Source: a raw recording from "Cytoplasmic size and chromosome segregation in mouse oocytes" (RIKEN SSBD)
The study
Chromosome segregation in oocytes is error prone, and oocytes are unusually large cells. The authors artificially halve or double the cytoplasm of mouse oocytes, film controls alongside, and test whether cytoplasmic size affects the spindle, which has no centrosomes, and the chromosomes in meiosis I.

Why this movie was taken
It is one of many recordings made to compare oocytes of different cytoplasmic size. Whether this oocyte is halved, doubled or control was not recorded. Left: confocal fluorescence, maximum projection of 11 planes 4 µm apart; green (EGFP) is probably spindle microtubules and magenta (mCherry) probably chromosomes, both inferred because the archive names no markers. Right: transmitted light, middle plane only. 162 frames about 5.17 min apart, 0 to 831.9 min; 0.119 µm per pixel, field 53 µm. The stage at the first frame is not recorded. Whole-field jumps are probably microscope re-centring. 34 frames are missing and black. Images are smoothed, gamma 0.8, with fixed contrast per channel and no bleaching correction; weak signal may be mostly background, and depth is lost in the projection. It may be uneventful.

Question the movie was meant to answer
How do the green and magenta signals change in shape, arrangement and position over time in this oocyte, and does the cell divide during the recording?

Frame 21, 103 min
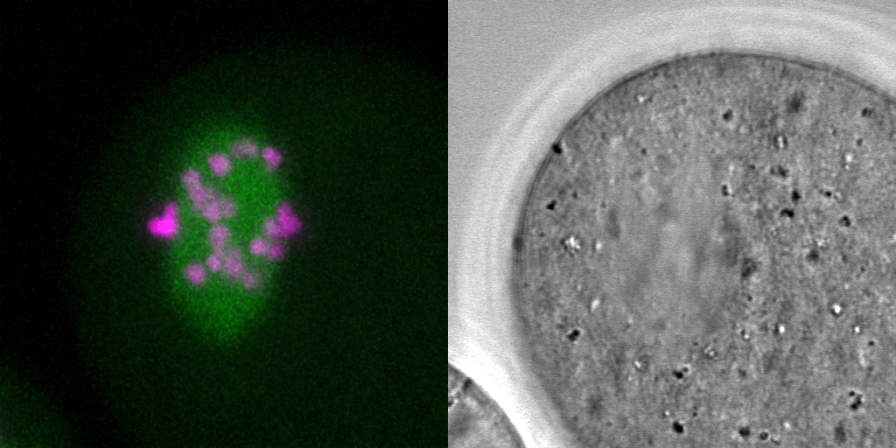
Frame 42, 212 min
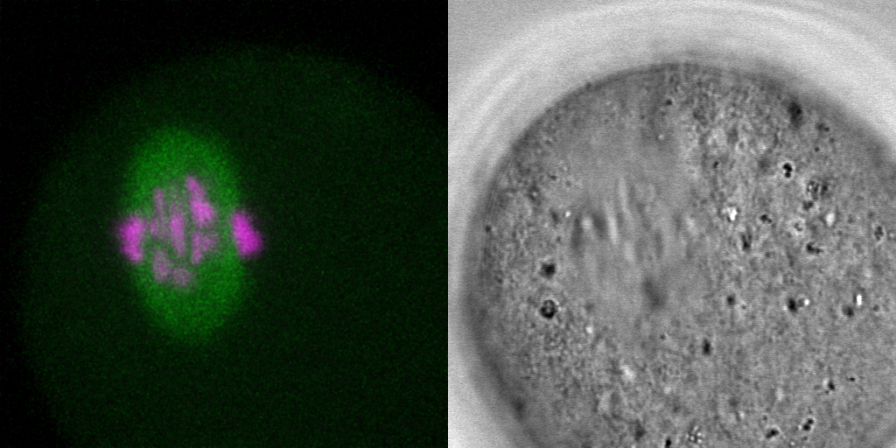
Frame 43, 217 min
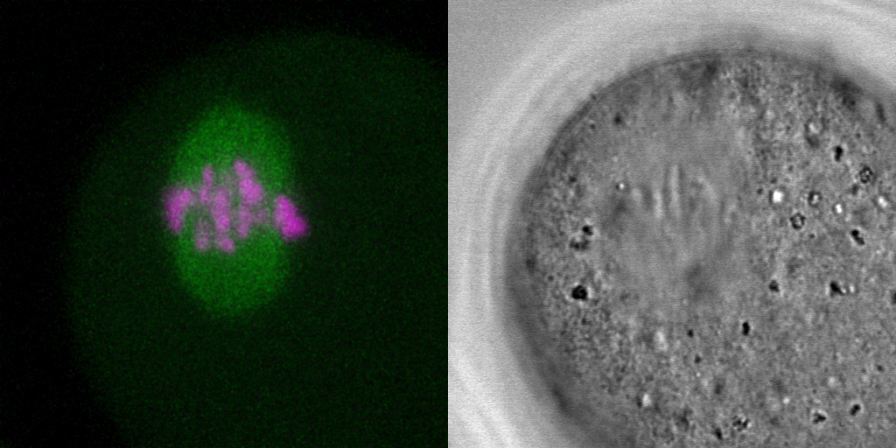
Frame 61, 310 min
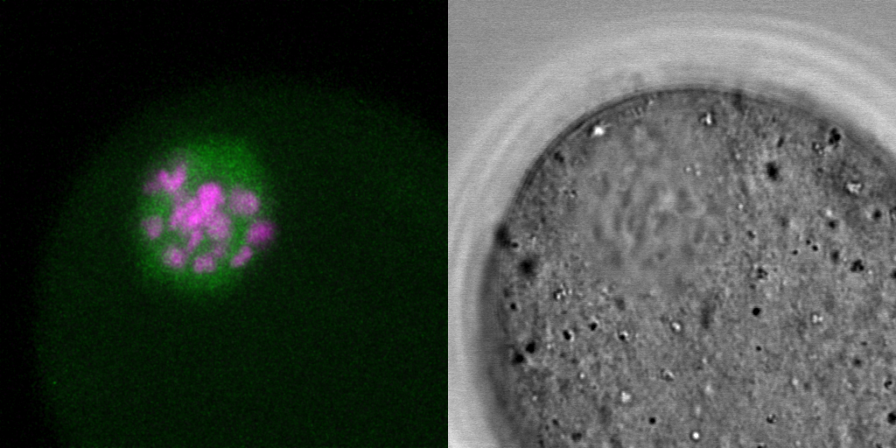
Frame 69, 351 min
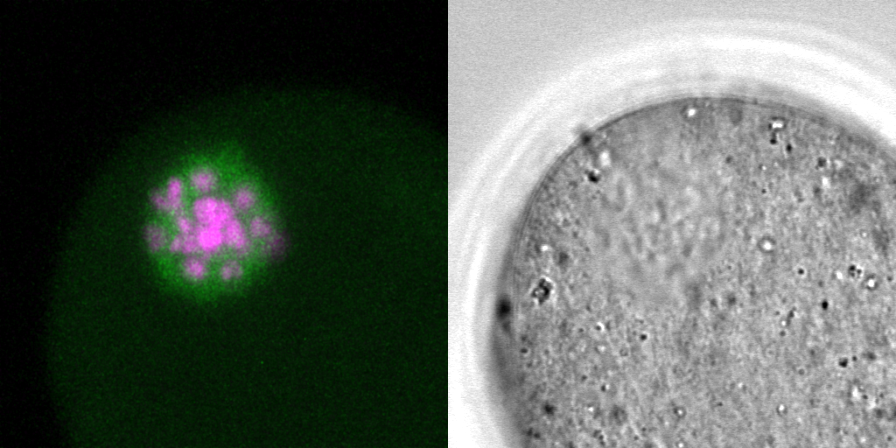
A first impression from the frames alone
The spindle comes nearer the cortex flank-first, not pole-first. Seen: at 103-264 min the spindle lies with its side, not a pole, toward the nearest visible cortex. At 310-537 min it is viewed largely end-on, and at 579-620 min it is side-on and again nearly parallel to that cortex. Its chromosomes meanwhile go from about 16-17 to 11-12 µm from the edge (notes). Known: mouse meiosis I spindles usually migrate along their long axis with one pole leading. Inference: in a cell of about 55-59 µm, a 24-27 µm spindle may be too long relative to the radius for pole-led migration, or ordinary migration may have failed and the flank drifted in. The main caution is that the closest cortex may lie above or below the image plane. During the end-on period a pole could then have been pointing at it.

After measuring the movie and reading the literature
Egg spindle nears cell edge; leading side unclear
In one mouse egg the chromosome-separating spindle ended up lying sideways near the cell edge, but while it moved closer it was tipped out of the picture plane, so these images cannot show whether its side or its end led the way.

The test that would decide this claim, 3D pole positions against the whole cell surface, cannot be run: the movie is a maximum projection and the stacks are not available. Flank-first approach was directly measured in 0 of 1 approaches here and in none of the three other movies.

What is seen: in this single oocyte the chromosomes go from 16-17 to 10.7-11.5 µm from the projected edge. Early, the side-on spindle is oblique to the nearest edge, 38-49°, not flank-on as the reader wrote. Late, at frames 112-118, it is flank-on at 81°. The fall occurs while the spindle foreshortens from about 24 to 17 µm, so its axis points largely along the viewing direction and the leading face cannot be read.

Projection could therefore have produced much of the appearance. If the cell or spindle turned, depth offset would become visible offset. Supporting this, only y changes while x is constant, and the transmitted edge sharpens as the spindle appears nearer (rho 0.67; L48 0.60; L11 0.72). I first leaned on this strongly, but the extra test weakens it. After detrending, the link vanishes here (-0.05), frame-to-frame changes show none in any movie, and including frames 4-17 it falls to 0.16. Sharp-edge frames at 15-17 already lie 16-17 µm from the edge, against 10.7 µm in the sharp-edge frames at 112-118, so some net approach is probably real. Granules did not follow the chromosomes (y correlation -0.15), and a tuned turn curve missed the middle of the fall. I hold mostly-turning at about 40%, oblique migration with re-orientation at 35%, flank-led at 20%.

Flank-on spindles recur in two of three other movies, L48 and L11 (medians 69° and 68°). L29 does not clearly show it (6-55°), correcting my by-eye view. The reader's mechanism, a spindle too long for a small cell, is untested; the larger L11 cell speaks mildly against it.

In PMC6168559, the nearest paper opened, MI migration is called pole-first, yet non-perpendicular spindles at anaphase onset are common and parallel metaphase I spindles are cited. PMC6959240 supports pole-led movement. PMC7341875 shows longer spindles still migrate. The record does not mention the point, and the paper itself could not be read.

Verdict: end position and projected drift confirmed in one oocyte; leading face undetermined; no mechanism tested; low interest.

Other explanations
1. Truly flank-led approach: about 20%. For: angle 55-63° at sharp-edge frames 15-17 and 63-84° in the nascent spindle at 9-12, 81° at 112-118; some in-plane movement occurred with the axis largely along z. If view change (a) is right, the same geometry makes the spindle already about 67° to the radius at the start, so flank-facing without approaching. Against: oblique at frames 21-51, unmeasured during the fall.
2. Pure pole-led migration along z, then rotation: under 5%; it would not itself give the 8 µm in-plane shift in y.
3. Segmentation or re-centring artefact: under 5%; positions are relative to the outline in each frame.
Separate question, the size mechanism (spindle too long for a small cell): untested, size class not recorded. One larger cell, L11 (R about 31 µm), also has a flank-on spindle (69-84°), which speaks mildly against it. L29, probably doubled (two nuclei), is not clearly flank-on, so I withdraw it as counter-evidence.

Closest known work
PMC6168559 (opened), nearest: mouse MI. Calls migration pole-first, cites reports of parallel metaphase I spindles that rotate after anaphase, and measured midzone-to-cortex distance in 14 non-perpendicular and 16 perpendicular spindles at anaphase onset. Same: near-cortex non-perpendicular MI spindles. Differs: no altered cytoplasmic volume, earlier orientation history not compared. Left as new: at most one unresolved approach path.
PMC7341875 (opened): Nampt-depleted oocytes with longer spindles (39.9 v 33.6 µm) still move off-centre; speaks against length blocking migration.
PMC6959240 (opened): FMN2 recruited to one pole drives movement with the opposite pole leading (21/23).
PMC8448345 (opened): metaphase II spindle held parallel to cortex; different division.
PMC4728387, PMC4757572 (not opened, search openings only): spindle size and cytoplasm.

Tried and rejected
Needed tests that cannot be run: 3D pole positions and distance to the true nearest cortex (raw stacks absent); comparison of halved, control and doubled cells (class unrecorded).
Granule translation: 72 accepted steps, correlation with chromosomes y -0.15, x 0.33; does not support rolling.
Granule rotation, frames 104-119: sums about -37° v -38° for chromosomes, but peaks only 0.06-0.25 and a shared fitted centre; control (same frame turned 6°) recovered. Suggestive only.
Section-radius depth: blur makes it uncertain; the section radius did not shrink as a large depth offset predicts.
Focus test after detrending and differencing: fails in this movie, as reported above.
L29: first outline fits failed; refitted on transmitted light, which contradicted my by-eye reading.

